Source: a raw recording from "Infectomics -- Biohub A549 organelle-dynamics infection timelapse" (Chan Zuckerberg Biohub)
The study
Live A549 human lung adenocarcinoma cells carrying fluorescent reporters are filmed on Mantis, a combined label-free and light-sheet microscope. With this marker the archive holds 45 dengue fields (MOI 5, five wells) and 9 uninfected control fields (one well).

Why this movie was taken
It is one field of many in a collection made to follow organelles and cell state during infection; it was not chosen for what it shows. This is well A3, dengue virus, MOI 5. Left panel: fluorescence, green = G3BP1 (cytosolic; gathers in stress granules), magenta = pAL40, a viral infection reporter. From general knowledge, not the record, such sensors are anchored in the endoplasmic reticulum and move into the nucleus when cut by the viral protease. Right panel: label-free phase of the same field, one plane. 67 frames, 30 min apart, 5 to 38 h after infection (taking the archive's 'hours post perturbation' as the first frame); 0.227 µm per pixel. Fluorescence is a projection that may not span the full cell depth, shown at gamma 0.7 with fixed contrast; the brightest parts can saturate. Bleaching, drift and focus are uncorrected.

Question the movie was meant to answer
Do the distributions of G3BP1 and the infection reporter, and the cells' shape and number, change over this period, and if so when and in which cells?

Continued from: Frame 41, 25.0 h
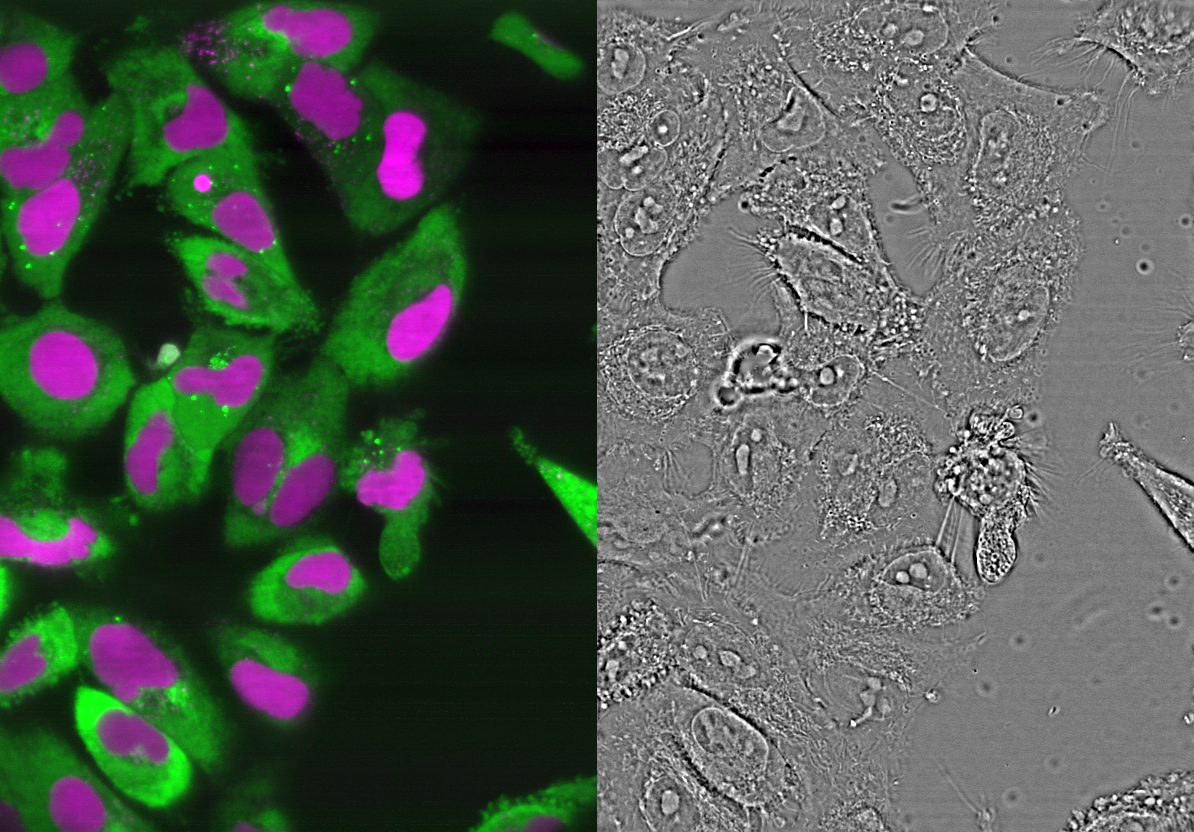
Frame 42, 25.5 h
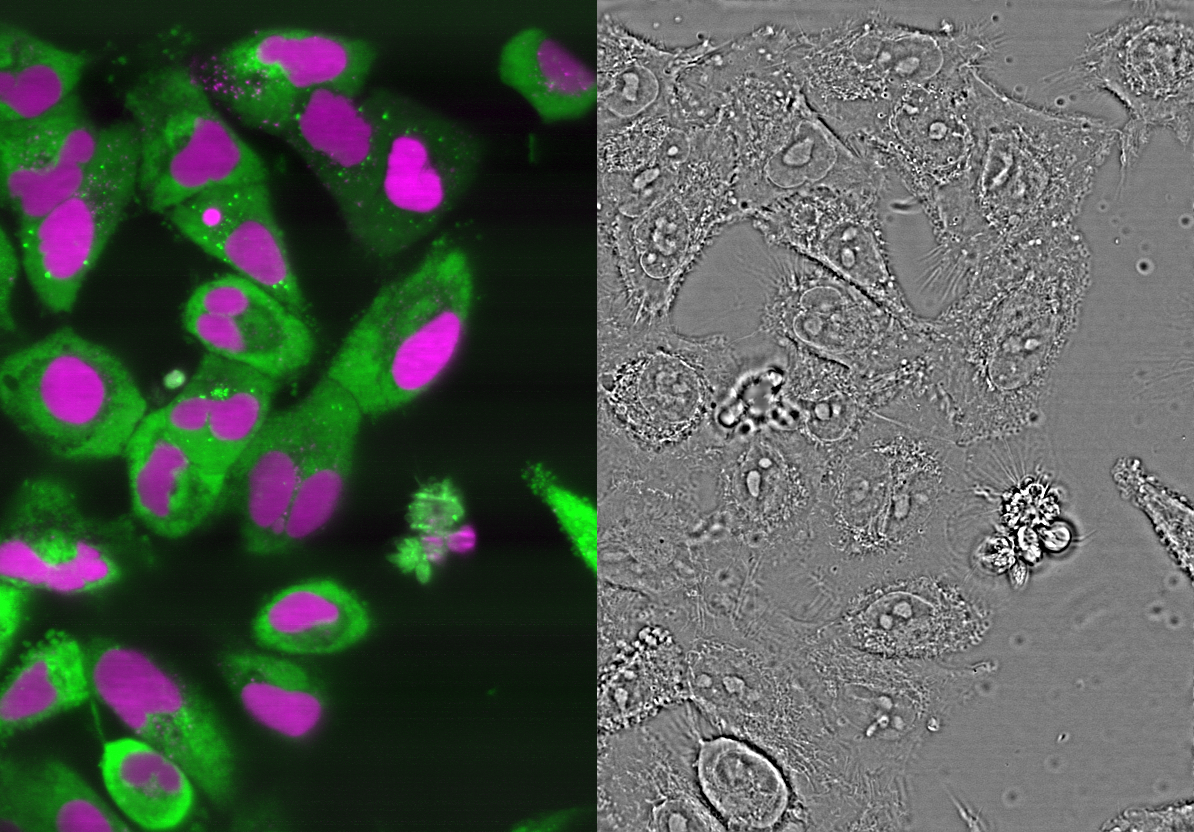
The free-edge cell completes its collapse, making it the second likely death here and settling that its contraction at 25.0 h was not reversible. Within 30 minutes it breaks into a cluster of refractile lobes still carrying G3BP1. Its single bright nucleus is gone: most pAL40 has left or dispersed, with one small lobe still strongly labelled. Apoptosis probably explains this, with actomyosin driving blebs into apoptotic bodies as the nucleus fragments. Daughters of mitosis would be fewer and more equal. The cell had high nuclear pAL40, recurring granules and vacuoles beforehand, but their causal role is unproven.

Stress granules meanwhile increase elsewhere. The narrow central cell with the micronucleus-like body and the upper chain's neighbouring cells show more scattered G3BP1 foci, while the recovered cell with two nuclear profiles gains a few small ones near its upper margin. Losing vacuoles therefore may not mean stress has ended.

A G3BP1-bright cell at the lower left becomes more compact but keeps its nucleus, so neither mitosis nor death is established.

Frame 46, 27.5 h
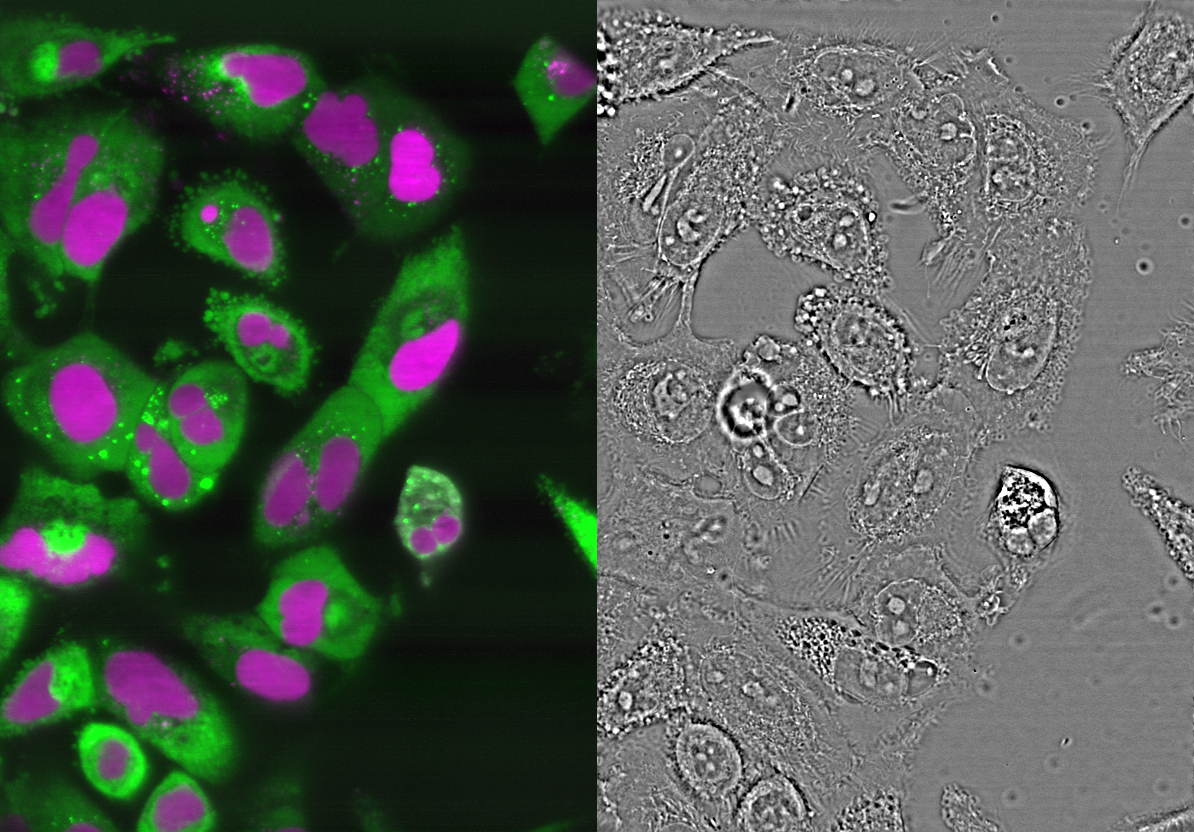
Stress granules, the likely sign of stalled translation, spread around the first corpse. Beneath it, the lower single-nucleus cell forms many G3BP1 granules abruptly by 26.0 h, and they stay large and round to 27.5 h. Its adjoining neighbour keeps only a tight perinuclear cluster. The large left cell shows clear vacuoles at 26.0 h, loses them by 27.0 h and has scattered granules again by 27.5 h, so both responses can recur without immediate death.

The narrow central cell and the lobed-nucleus cell below it pull away from their neighbours, contract and become fringed with beads. Phase shows matching surface blebs, so these are not granules; cortical contractility is likely, and both retain nuclear pAL40.

The compact lower-left cell was entering mitosis: pAL40 leaves its nucleus by 26.0 h, two daughters appear by 27.0 h, and both have pAL40-filled nuclei.

The second dying cell's lobes draw into one compact body holding two pAL40-rich spheres, probably nuclear fragments, supporting apoptosis.

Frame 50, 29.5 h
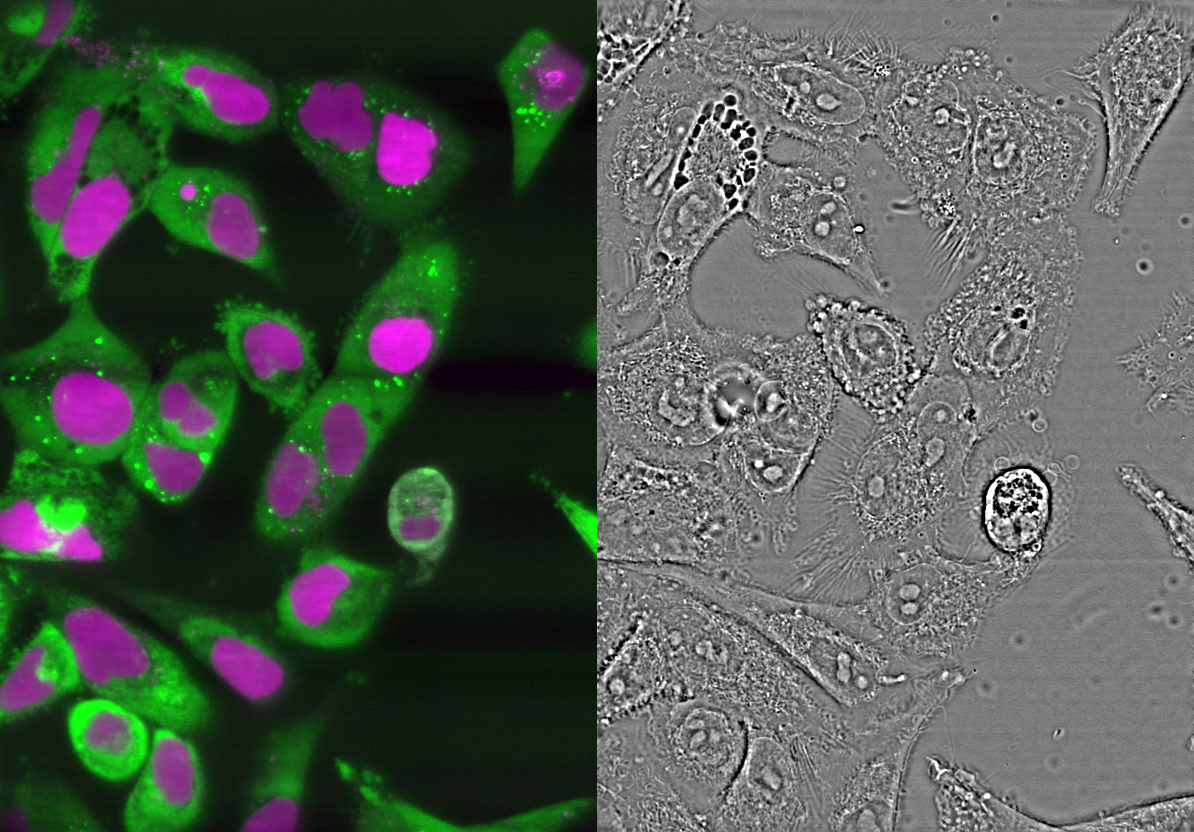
Vacuolation and stress granules keep arising cell by cell, and both still look reversible. The upper-left paired cells are intact at 28.5 h; by 29.0 h large vacuoles open beside their nuclei, and by 29.5 h they have enlarged, with G3BP1 confined to the cytosol between them. Swollen ER or macropinosomes remain possible. By contrast, the vacuoles in a lower cell, prominent at 27.5 h, are largely gone by 28.5 h while it stays spread.

The elongated, pAL40-bright cell at the outer margin shows small vacuoles by 29.0 h, then scattered G3BP1 foci at 29.5 h as its nucleus rounds. The isolated upper-right cell gains foci by 29.0 h although its nuclear pAL40 is weak, so strong nuclear reporter is not required for granules.

The narrow central cell loses its blebs and respreads by 29.0 h, supporting reversible contractility; the lobed-nucleus cell briefly elongates but still blebs. The second corpse rounds and loses G3BP1 contrast. No new division or death is evident.

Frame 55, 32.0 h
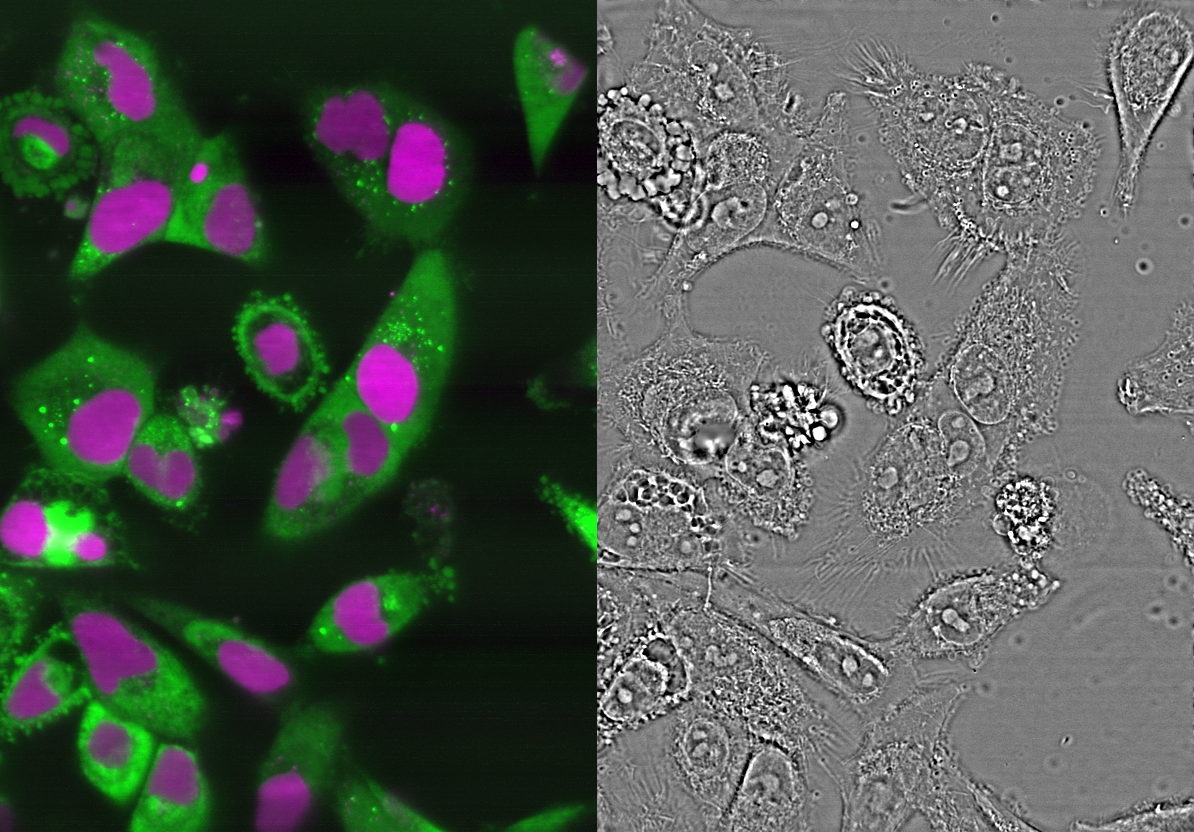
Death is accelerating, with two more likely apoptoses. Beneath the first corpse, the neighbour with the perinuclear granules has a deeply cleft nucleus by 30.0 h; by 31.0 h it contracts and blebs, its nucleus drawn into a dumbbell still holding pAL40. By 32.0 h only small lobes and pAL40-rich fragments remain, unlike mitotic daughters. In the upper-left pair, vacuoles shrink by 30.5 h and are gone by 31.0 h, but the cell with the elongated nucleus breaks into refractile lobes by 31.5 h. Its partner survives, so losing vacuoles does not guarantee recovery for the pair. A cell from the left edge, with a ring-shaped G3BP1 mass beside its nucleus, moves into the vacated space and rounds behind a halo of blebs by 32.0 h.

The second corpse loses most G3BP1 and pAL40 between 29.5 and 30.5 h as a large bubble appears and its body turns granular, probably secondary necrosis with membrane rupture.

The lobed-nucleus cell rounds further: its nucleus shrinks and a G3BP1-poor zone surrounds it, but it holds together, so whether its blebbing is terminal is unclear. The isolated upper-right cell's granules fade without death, so granules still appear reversible.

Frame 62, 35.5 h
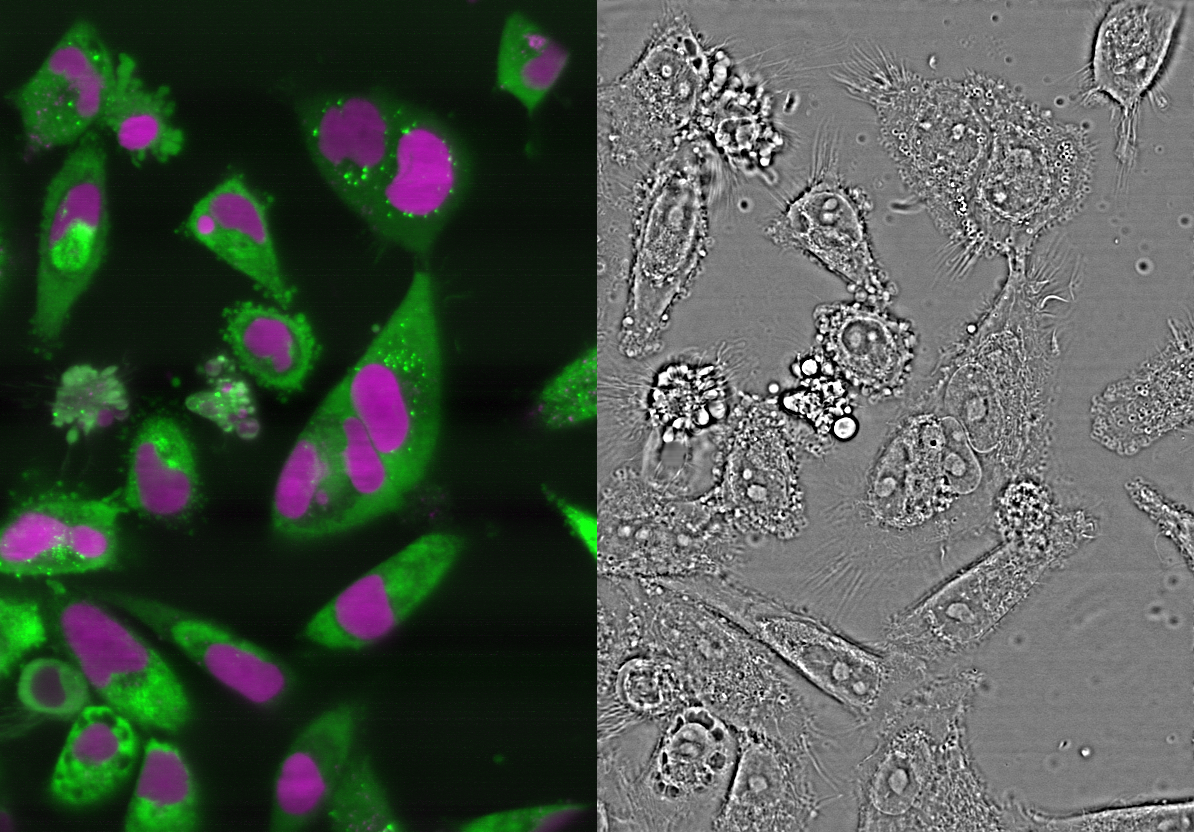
Death continues while several stressed cells recover. The large, granule-bearing cell at the left is spread at 33.0 h, breaking up at 33.5 h and by 34.0 h a cluster of refractile lobes with pAL40-rich fragments, probably another apoptosis; its remaining pAL40 then fades. In the upper-left group, the large pAL40-bright cell stays spread through 35.0 h, then by 35.5 h pulls away, blebs and compacts its still-labelled nucleus. Death is likely beginning, though contraction alone is reversible.

Its rounded neighbour shows this, respreading from 34.5 h with a juxtanuclear G3BP1 mass. The lobed-nucleus cell still blebs, but its nucleus enlarges and G3BP1 refills the surrounding zone, so hours of blebbing need not end in prompt death.

At the left edge, vacuoles clear by 34.0 h, while a G3BP1-bright lower-left cell becomes vacuolated. Its blebbing neighbour shrinks to a ball with dim nuclear pAL40, probably failing. The upper chain keeps G3BP1 granules, now larger, without collapsing, so persistent stress need not kill quickly.

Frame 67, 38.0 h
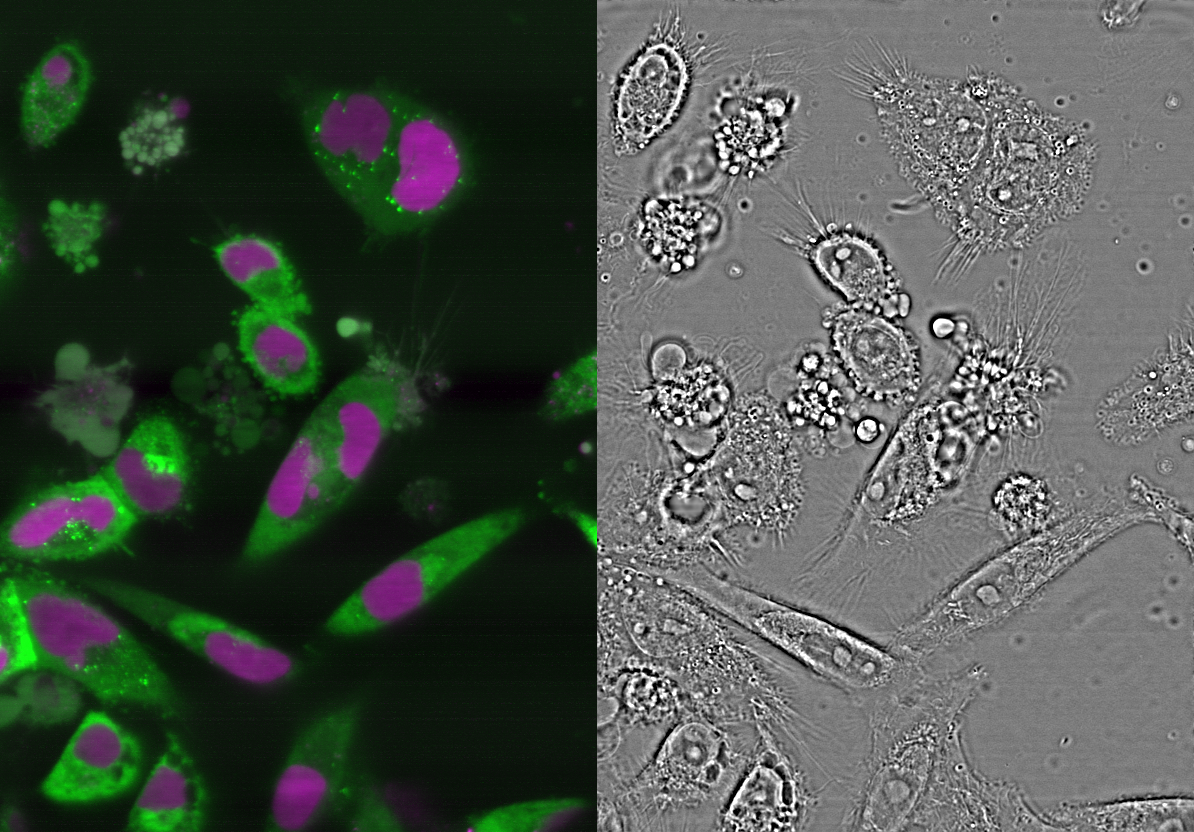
Death now overtakes cells that had looked stable or recovering. The upper-left cell finishes collapsing by 36.0 h, with two pAL40-rich bodies beside its lobes. Its respread neighbour with the juxtanuclear G3BP1 mass lasts through 36.5 h but is fragmented by 37.0 h, so that recovery was temporary. In the same half hour, the granule-bearing cell below the upper pair breaks apart; by 37.5 h it has lost most G3BP1, probably through early membrane rupture. The cell with two nuclear profiles, which has passed through both granules and vacuoles, survives beside it, and the upper pair still keeps its granules, so their link to death remains loose.

Older corpses swell into pale bubbles, and the lower-left ball becomes a dim ghost, suggesting secondary necrosis. Vacuoles largely clear from its neighbour but open in the next cell.

The sequence is therefore cell by cell: nuclear pAL40 rises from about 9 h, granules appear from about 14 h, and deaths from 20 h. Two uninfected fields show none of the nuclear gain, granule clusters or vacuole clusters and grow nearly confluent by 38 h, with only one corpse-like body noticed, while a second infected well repeats the sequence. Infection is therefore the most likely cause, although the controls share one well.

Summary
Dengue-exposed A549 cells pass through several asynchronous states. Viral translation at the ER should produce a protease that frees pAL40 into nuclei, while stalled translation condenses G3BP1 into stress granules. At 5 h G3BP1 is smooth and pAL40 is mainly in cytoplasmic puncta. Cells keep dividing, repeatedly from 6.5 to 13.5 h and again near 19 and 26 h. Nuclear pAL40 rises from about 9 h: the typical nucleus goes from about 0.7 of its surrounding cytoplasm at 5 h to 2 times it at 10.5 h and 5 times at 15 h. Mitosis releases it and daughters soon refill, so much of it is soluble and probably imported. Probable granules appear from about 14 h in single cells, then gather, persist or fade. Vacuoles open from 21.5 h and often close again. The first likely apoptosis begins at 20 h, the second at 25 h, and more follow after 30 h. By 38 h corpses and gaps replace much of the sheet, though some cells survive, several with smooth G3BP1.

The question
Yes for all of them. pAL40 shifts from puncta to nuclei (5.0 against 10.5, 12.0 and 19.0 h) in nearly all cells, at different speeds. G3BP1 goes from smooth to granular in scattered cells (14.5, 17.5 and 25.5 h; still in the upper pair at 38.0 h). Cells round to divide (19.0 h), then bleb, vacuolate and fragment (20.0, 25.5, 32.0 and 38.0 h). Divisions add cells early and deaths remove them late, but migration across the borders prevents an exact count. In two uninfected fields nuclear pAL40 stays at or below about the cytoplasmic level, no granule or vacuole clusters were seen, and the sheet fills in with one corpse-like body noticed. A second infected well repeats the nuclear gain, granules, vacuoles and deaths. Infection is therefore the likely cause; the controls come from one well, and blebs or thick cytoplasm can mimic granules.

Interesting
First, a cell with high nuclear pAL40 divides at 18.5 to 19.5 h, and both daughters refill their nuclei by the first frame after division. Division might pass infection on without a new entry event. I am confident of the division and refilling, and fairly confident the cell was infected, since uninfected nuclei never fill; tracking lineages and staining for NS3 or double-stranded RNA would test it.

Second, the median nuclear pAL40 falls to about half between 20 and 38 h. Failing reporter synthesis, turnover, bleaching or death of the brightest cells could explain it. I am confident of the fall but not its cause; following single survivors and measuring protein synthesis would test it. Notched and lobed nuclei, by contrast, also occur in uninfected cells, so they are weak evidence of a viral effect.

Third, granules and vacuoles fit death poorly: the upper pair keeps granules to 38.0 h, and the cell with two nuclear profiles forms granules at 14 h, vacuolates at about 22 h, clears by 24.5 h and is alive at 38.0 h. Both may be reversible stress responses. I am moderately confident; single-cell survival analysis, PKR knockout and an ER-lumen marker would help.

